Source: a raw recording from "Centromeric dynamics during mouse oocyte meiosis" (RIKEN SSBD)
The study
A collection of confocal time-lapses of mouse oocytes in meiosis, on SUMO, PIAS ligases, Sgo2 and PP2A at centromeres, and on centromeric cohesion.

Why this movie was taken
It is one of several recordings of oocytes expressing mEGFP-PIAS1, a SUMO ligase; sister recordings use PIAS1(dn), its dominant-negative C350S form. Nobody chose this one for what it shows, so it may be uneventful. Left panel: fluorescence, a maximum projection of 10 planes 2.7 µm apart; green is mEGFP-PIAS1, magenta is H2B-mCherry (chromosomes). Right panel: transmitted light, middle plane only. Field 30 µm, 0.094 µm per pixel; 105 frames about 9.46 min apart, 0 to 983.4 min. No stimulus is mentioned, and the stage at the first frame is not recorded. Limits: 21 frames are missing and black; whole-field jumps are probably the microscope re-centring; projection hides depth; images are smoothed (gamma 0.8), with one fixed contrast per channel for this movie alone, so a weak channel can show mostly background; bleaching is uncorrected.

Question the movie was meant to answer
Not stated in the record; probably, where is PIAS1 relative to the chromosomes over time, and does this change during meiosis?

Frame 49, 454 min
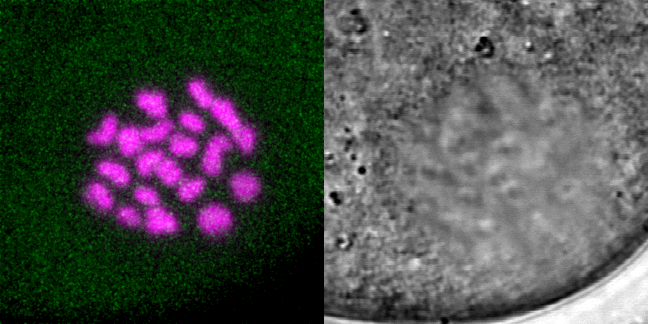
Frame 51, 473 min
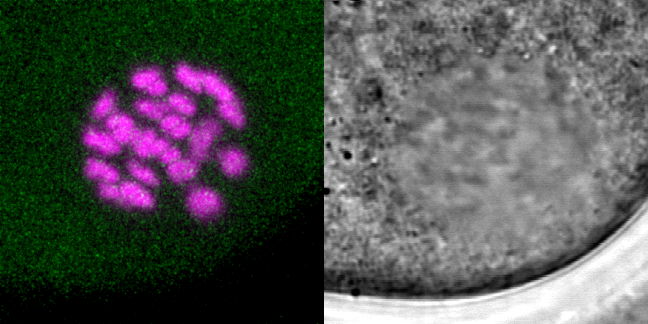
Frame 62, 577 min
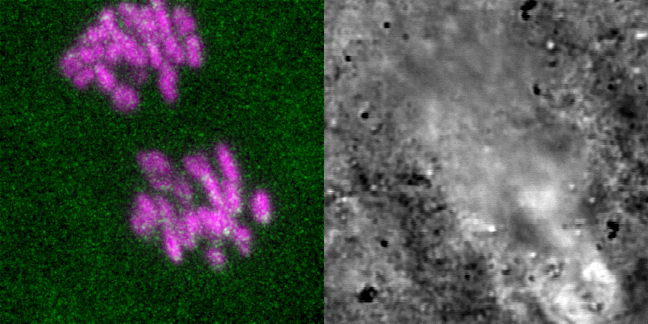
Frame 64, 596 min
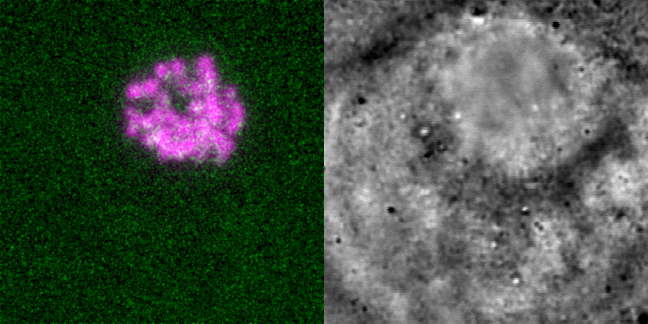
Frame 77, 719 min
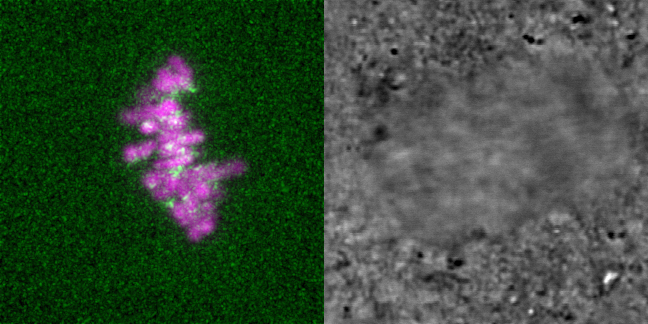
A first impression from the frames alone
PIAS1 changes from a diffuse chromosome coat to strong discrete patches between the two divisions. Seen: about 1.5 times the gaps along whole bivalents at 558 min, brighter specks as homologues part (577-586 min), large patches at chromosome ends and junctions by 671 min, still strong at 700 min, then shrinking by 719 min. Cytoplasmic signal looks nearly steady over the same interval, so accumulation alone seems insufficient. Lack of tension alone also explains it poorly, because unaligned bivalents in prometaphase I had no patches, although PIAS1 was then scarcer. Inference: the fall in CDK1 activity or separase action at anaphase I may create binding sites, for example newly exposed or SUMO-modified pericentromere proteins, and return to metaphase may remove them.

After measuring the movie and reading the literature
SUMO ligase PIAS1 patches appear between meiotic divisions
In both mouse eggs that divided in these films, a protein that attaches the small tag SUMO went from a faint coat on the chromosomes to bright patches after the first division; in two eggs with a mutant form it did not.

No movie tests a cause: CDK1, separase and SUMO are untouched, centromeres are unmarked, and the probable source paper could not be opened. What follows is localisation in two dividing wild-type oocytes, two undivided ones and two dividing mutant-form ones.

The change is real. Late in metaphase I PIAS1 lies along whole bivalents at about 1.6 times the cytoplasm. As homologues part, specks appear and the coat brightens. When the egg's chromosomes next separate from the telophase mass, PIAS1 sits in bright patches at their ends and junctions, at least 8 times the cytoplasm, no longer following H2B. As the metaphase II plate forms the patches shrink; at frame 79 none exceeds 4 times the cytoplasm, but some specks return later, up to 10 at frame 103. Cytoplasmic PIAS1 barely changes up to the peak.

The sequence up to the patches repeats in L17, which reaches 14 times the cytoplasm about 90 min after anaphase: 2 of 2. Fading is visible in one, because L17's chromosomes leave the field. L5 and L6 never divide. Their PIAS1 climbs, by a rough noise calibration, to about twice the main oocyte's, without large patches: 0 of 2. Against a strict reading, L6 gains weak specks at bivalent ends. In 2 of 2 dividing oocytes the dominant-negative form shows no chromosome enrichment in the frames measured, though L20 held little protein at division.

Projection flattens depth and could merge neighbouring spots, but it does not create the patches: they are clearest when chromosomes are spread, and the mutant form, projected alike, has none. Saturation only lowers the peak. The missing frames hide the onset.

The proposed cause is only partly supported. Passage through the division matters, but the largest patches come over an hour after anaphase, when CDK1 should be rising again (established knowledge, not measured). Low tension may contribute. Polar-body chromatin, past the same anaphase, has a diffuse coat but no patches in the same frames in 2 of 2, so anaphase alone may not suffice; clumping and focus limit this. A pericentromeric site is inferred from position.

The result is probably the dataset's own. PMC12436617, the nearest paper opened, credits Ding et al. 2018 with showing that PIAS is required for pericentromeric cohesin after anaphase I, and the file name points to its Figure S2C. What may be left is the timing of the burst in prometaphase II and its absence from the polar body. I score it as sound but largely already explained.

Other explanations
1. Dose or elapsed time as the main cause (about 10%): against, 0 of 2 undivided oocytes make large patches; for, L6 late specks and the late metaphase II return in the main movie.
2. Lack of tension / unaligned chromosomes (about 25% as a contributor): for, patches peak before alignment and shrink as the plate forms (1 of 1 oocyte where this is visible); against, prometaphase I bivalents have none, though PIAS1 was then scarcer.
3. Projection overlap or compaction (about 3%): against, patches are brightest when chromosomes are spread, green-red correlation is 0.08, and PIAS1(dn) projected the same way shows none in 2 of 2.
4. Display scaling, saturation, focus (under 2%): ratios are within-frame; saturation only lowers the peak.
5. Aggregates of overexpressed active protein (about 10%): against, patches are chromosome-bound and shrink; only endogenous tagging would exclude it.
6. Too little PIAS1(dn) to see patches (about 10%): L20 cytoplasm is low at division (calibrated about 2-4); L21 was not calibrated. Patches at 8-14 times cytoplasm should still exceed background.

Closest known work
Nearest paper opened: PMC12436617, which cites Ding et al. 2018 for PIAS and SUMO being needed for pericentromeric cohesin after anaphase I in oocytes; same step and pathway, no PIAS1 imaging in the passages read. Left over: the time course of the patches.
Ding et al. 2018 Curr Biol (no PMC id found; NOT opened): the probable source.
PMC9194678 (opened): SUMO at pericentromeric heterochromatin and around chromosomes in mouse oocytes; concerns PML, no PIAS1 time course in the passages read.
PMC11496499 (opened): SUMO-2/3 with Aurora B about metaphase I; not PIAS1 after anaphase.
PMC5222697 (search abstract only): C. elegans PIAS/GEI-17 between homologues; different place and organism.
PMC7072534, PMC9656630, PMC8629431, PMC7617652 (opened): no match for the SUMO search terms. PMC8013787 (opened): nothing on PIAS in the passages returned.

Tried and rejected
Fading in L17 was looked for, but the egg chromosomes leave the field from about frame 63, so the later drop (5.1, 3.3, 2.3) is partly loss from view and does not count. Bright late foci in L17 (frame 103) sit in the degenerating polar body and were excluded. The green body beside telophase chromatin (main 66-67; L17 from 52) is off the chromosomes, probably spindle midzone or midbody remnant (inference); it was not counted, though near frames 66-67 it can raise p98/c. The noise calibration for L17 (correlation 0.88, about 11-13 units at its peak, above the main oocyte) was judged too weak to use. Absolute intensities were not compared across movies.

